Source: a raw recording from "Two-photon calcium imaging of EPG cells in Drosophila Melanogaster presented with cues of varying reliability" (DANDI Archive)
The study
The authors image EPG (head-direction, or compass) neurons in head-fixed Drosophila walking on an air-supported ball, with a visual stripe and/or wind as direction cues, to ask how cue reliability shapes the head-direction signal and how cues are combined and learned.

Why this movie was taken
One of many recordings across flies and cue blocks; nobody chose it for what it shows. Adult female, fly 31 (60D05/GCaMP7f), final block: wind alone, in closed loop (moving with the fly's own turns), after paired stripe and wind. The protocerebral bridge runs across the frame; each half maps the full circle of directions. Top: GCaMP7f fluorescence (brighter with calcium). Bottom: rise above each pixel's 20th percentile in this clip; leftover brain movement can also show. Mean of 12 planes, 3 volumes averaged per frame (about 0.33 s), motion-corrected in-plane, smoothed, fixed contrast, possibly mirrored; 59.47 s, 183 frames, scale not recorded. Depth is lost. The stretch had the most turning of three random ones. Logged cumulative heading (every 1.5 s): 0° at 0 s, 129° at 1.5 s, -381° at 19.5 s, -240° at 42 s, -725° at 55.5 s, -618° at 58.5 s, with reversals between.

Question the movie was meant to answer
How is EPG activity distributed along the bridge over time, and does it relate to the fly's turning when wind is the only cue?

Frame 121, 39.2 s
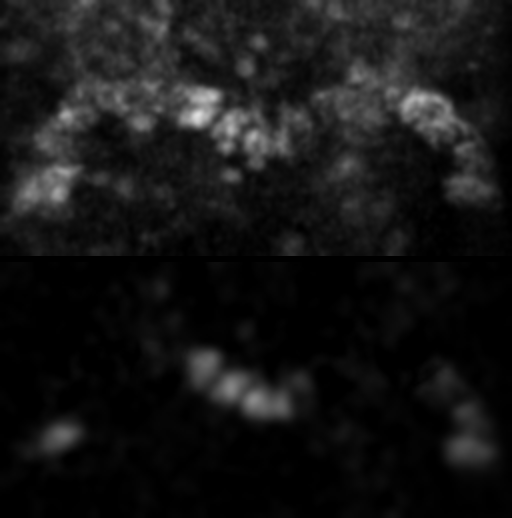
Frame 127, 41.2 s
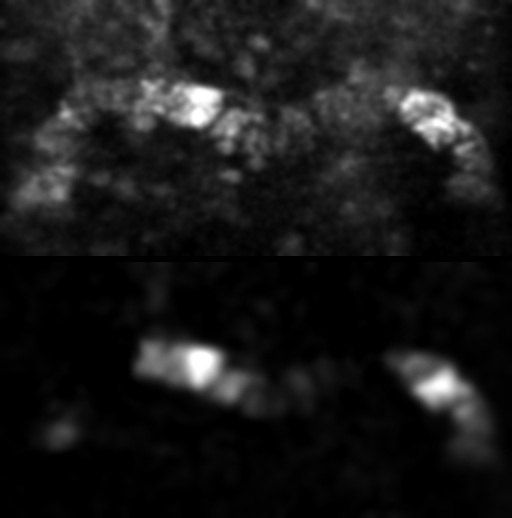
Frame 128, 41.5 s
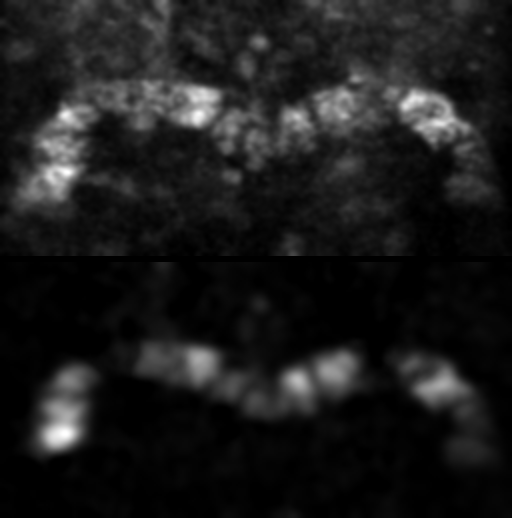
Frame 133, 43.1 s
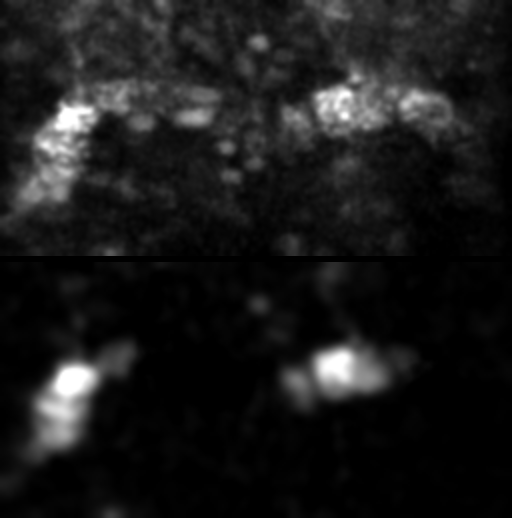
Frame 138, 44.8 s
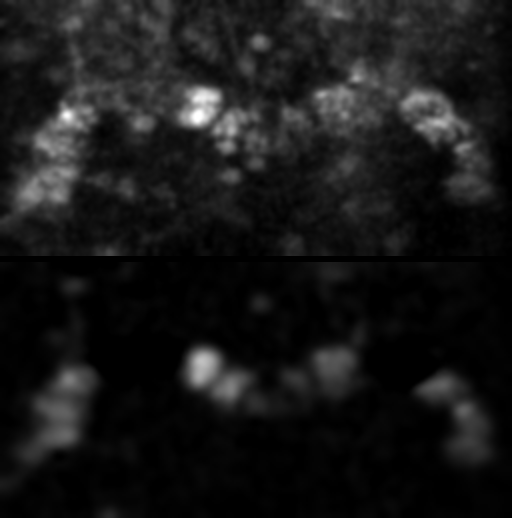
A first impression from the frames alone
A sharp, strong bump takes up a wrong heading for about two to three seconds, then returns without a matching turn. Seen: at 41.2 s both copies sit at the usual medial/lateral sites. At 41.5 s the first half's lateral arm and the second half's medial groups light while the old sites fade, and by 42.5-43.1 s one compact bright bump holds the new place. At 44.1-44.8 s the old and new sites coexist again, and by 45.7-46.1 s the bump is back. From the log, heading rose during the departure and fell during the return, so both moves run against the turn by the inferred route. Inference: the compass made a round trip that logged self-motion does not explain, and bump sharpness did not report accuracy. Candidates are a transient pull from wind ring neurons, a stripe-related association left from the paired block, or a spontaneous hop between two attractor states. A fast turn missed by 1.5 s heading sampling remains possible.

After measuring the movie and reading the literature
Fly compass briefly hops elsewhere, then returns
Once in a one-minute recording, one walking fly's internal compass signal moved for about two and a half seconds to a place nearly opposite to where the logged turning would put it, stayed bright and normally shaped there, and came back; why it did so is not known.

The tests that would settle the cause, full-rate heading, wind-nozzle position and single volumes, cannot be run on this material. What follows rests on one event in one fly.

EPG neurons carry one activity bump per half of the bridge, which should move as the fly turns. Here it does so loosely: best gain is about -1, but the offset wanders (R 0.69).

The reported event is there. Up to 41.2 s the bump moves as a rising heading predicts. Within one averaged frame it lights the first half's lateral arm and the second half's medial groups while the old sites fade. The halves agree except in the one mixed frame. The displaced bump is bright and no wider than usual. It cross-fades back over 43.8-45.4 s. Motion, saturation and repeated frames do not account for it.

At gain -1 the bump is off by 165 and 151° at the two heading samples inside the event, and by at most 32° at the three nearest outside. A fast turn hidden between samples therefore does not explain it. The glomeruli that the logged turn should sweep through stay dim, whereas a sweep at 31.7 s lights them. Averaging three volumes could disguise a very fast sweep: my simulation cannot tell a hop from a 0.1-0.2 s crossing or a short-way slide. A log-predicted crossing of 0.3 s or more should have shown. Summing planes loses depth but cannot exchange two places in both halves. The clip was chosen for much turning, so how often this happens is unknown.

The statement that both moves run against the turn holds only for the shorter way round; a cross-fade has no direction.

Several results weaken the case. Heading makes its own out-and-back trip at this time (-357, -240, -367). At gain 2.3 the surrounding samples agree better (R 0.67-0.75 against 0.32-0.41), and the fly's best gain with stripe and wind is -1.6, although gain 2-2.3 fits the whole clip worse. Shifting the log in time gives an equal outlier in 2 of 35 cases. A heading map finds two worse samples elsewhere.

In 1 of 5 other movies, the same fly with stripe and wind, a weaker bump moves away and back while the log changes by about 20°. Two testable movies show none; two cannot be tested.

The nearest paper opened, PMC5440168, already reports drift and large bump movements. What is left as new is a strong displaced bump that returns. I read it as a brief compass error of unknown cause, at 0.6.

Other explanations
1. A real out-and-back turn with a bump that overtravels, or a log that under-reports, 0.28. For: heading goes -357 (39 s), -240 (42 s), -367 (46.5 s), the same timing; R of the six samples rises to 0.67-0.75 at gain 2.3; ball data in the paper are LOWESS-smoothed; best gain -1.6 in the same fly's paired clip. Against: the zone such a turn must cross stays dim, most clearly in the slow return; gain 2-2.3 worsens the rest of the clip.

2. Wind-nozzle or ball-tracking fault, 0.1. No positive sign; no nozzle data here.

3. Chance mismatch between a loosely locked bump and heading: this is partly the same as the main reading, since the offset wanders anyway (R 0.69); 2 of 35 shifts match the event.

4. Seam or decoding artefact: rejected for the displaced period, seen directly in raw frames; phase in the two-place frames (128, 136-138) is not reliable.

5. Motion, focus or duplicated frames: rejected.

6. Calcium lag: best 0.25-0.5 s, too short.

7. A cause that needs the stripe absent: weakened, not excluded, by the one excursion in the stripe-plus-wind clip.

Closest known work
NEAREST OPENED: PMC5440168. Fly compass in darkness drifts, shows 'larger, low frequency shifts' from heading, and with P-EN neurons blocked makes large movements during small turns, ascribed to a weakened bump. Same: bump movement beyond the turn. Left as new: one displaced period with a strong bump, in an intact fly with a cue, ending in a return to the earlier offset.

PMC12321575 (opened): same flies and protocol; offsets remap over minutes, width tracks accuracy across individuals. No seconds-long round trip found.

PMC10060160 (opened): mouse head-direction network returns to its baseline orientation after brief exposure to a rotated cue. Differs: mouse, imposed shift.

PMC12724720 (opened by search words): nothing matching found. PMC9286743 (abstract only): quasi-continuous attractor model. PMC8115876 was not in the open collection; as a likely source on several competing offsets, it is a gap in this search.

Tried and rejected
Lags of -1 to 1.5 s do not remove the mismatch. Gains of 1.6-3 reduce it but fit the rest of the clip worse. My idea that the new place is the usual one for that heading was tested with 6 s either side left out: errors -105, -118 and 88° at 42, 43.5 and 45 s against a median of 33°, with two worse samples elsewhere. A two-place mixture fits the departure (R2 0.93-0.95) but the return only at 0.69-0.99, and simulation shows that such a fit cannot prove a hop. A principal-component phase was replaced by an arc-position phase. The slow 17-21 s drift in rec_15981937 was not counted as a repeat.

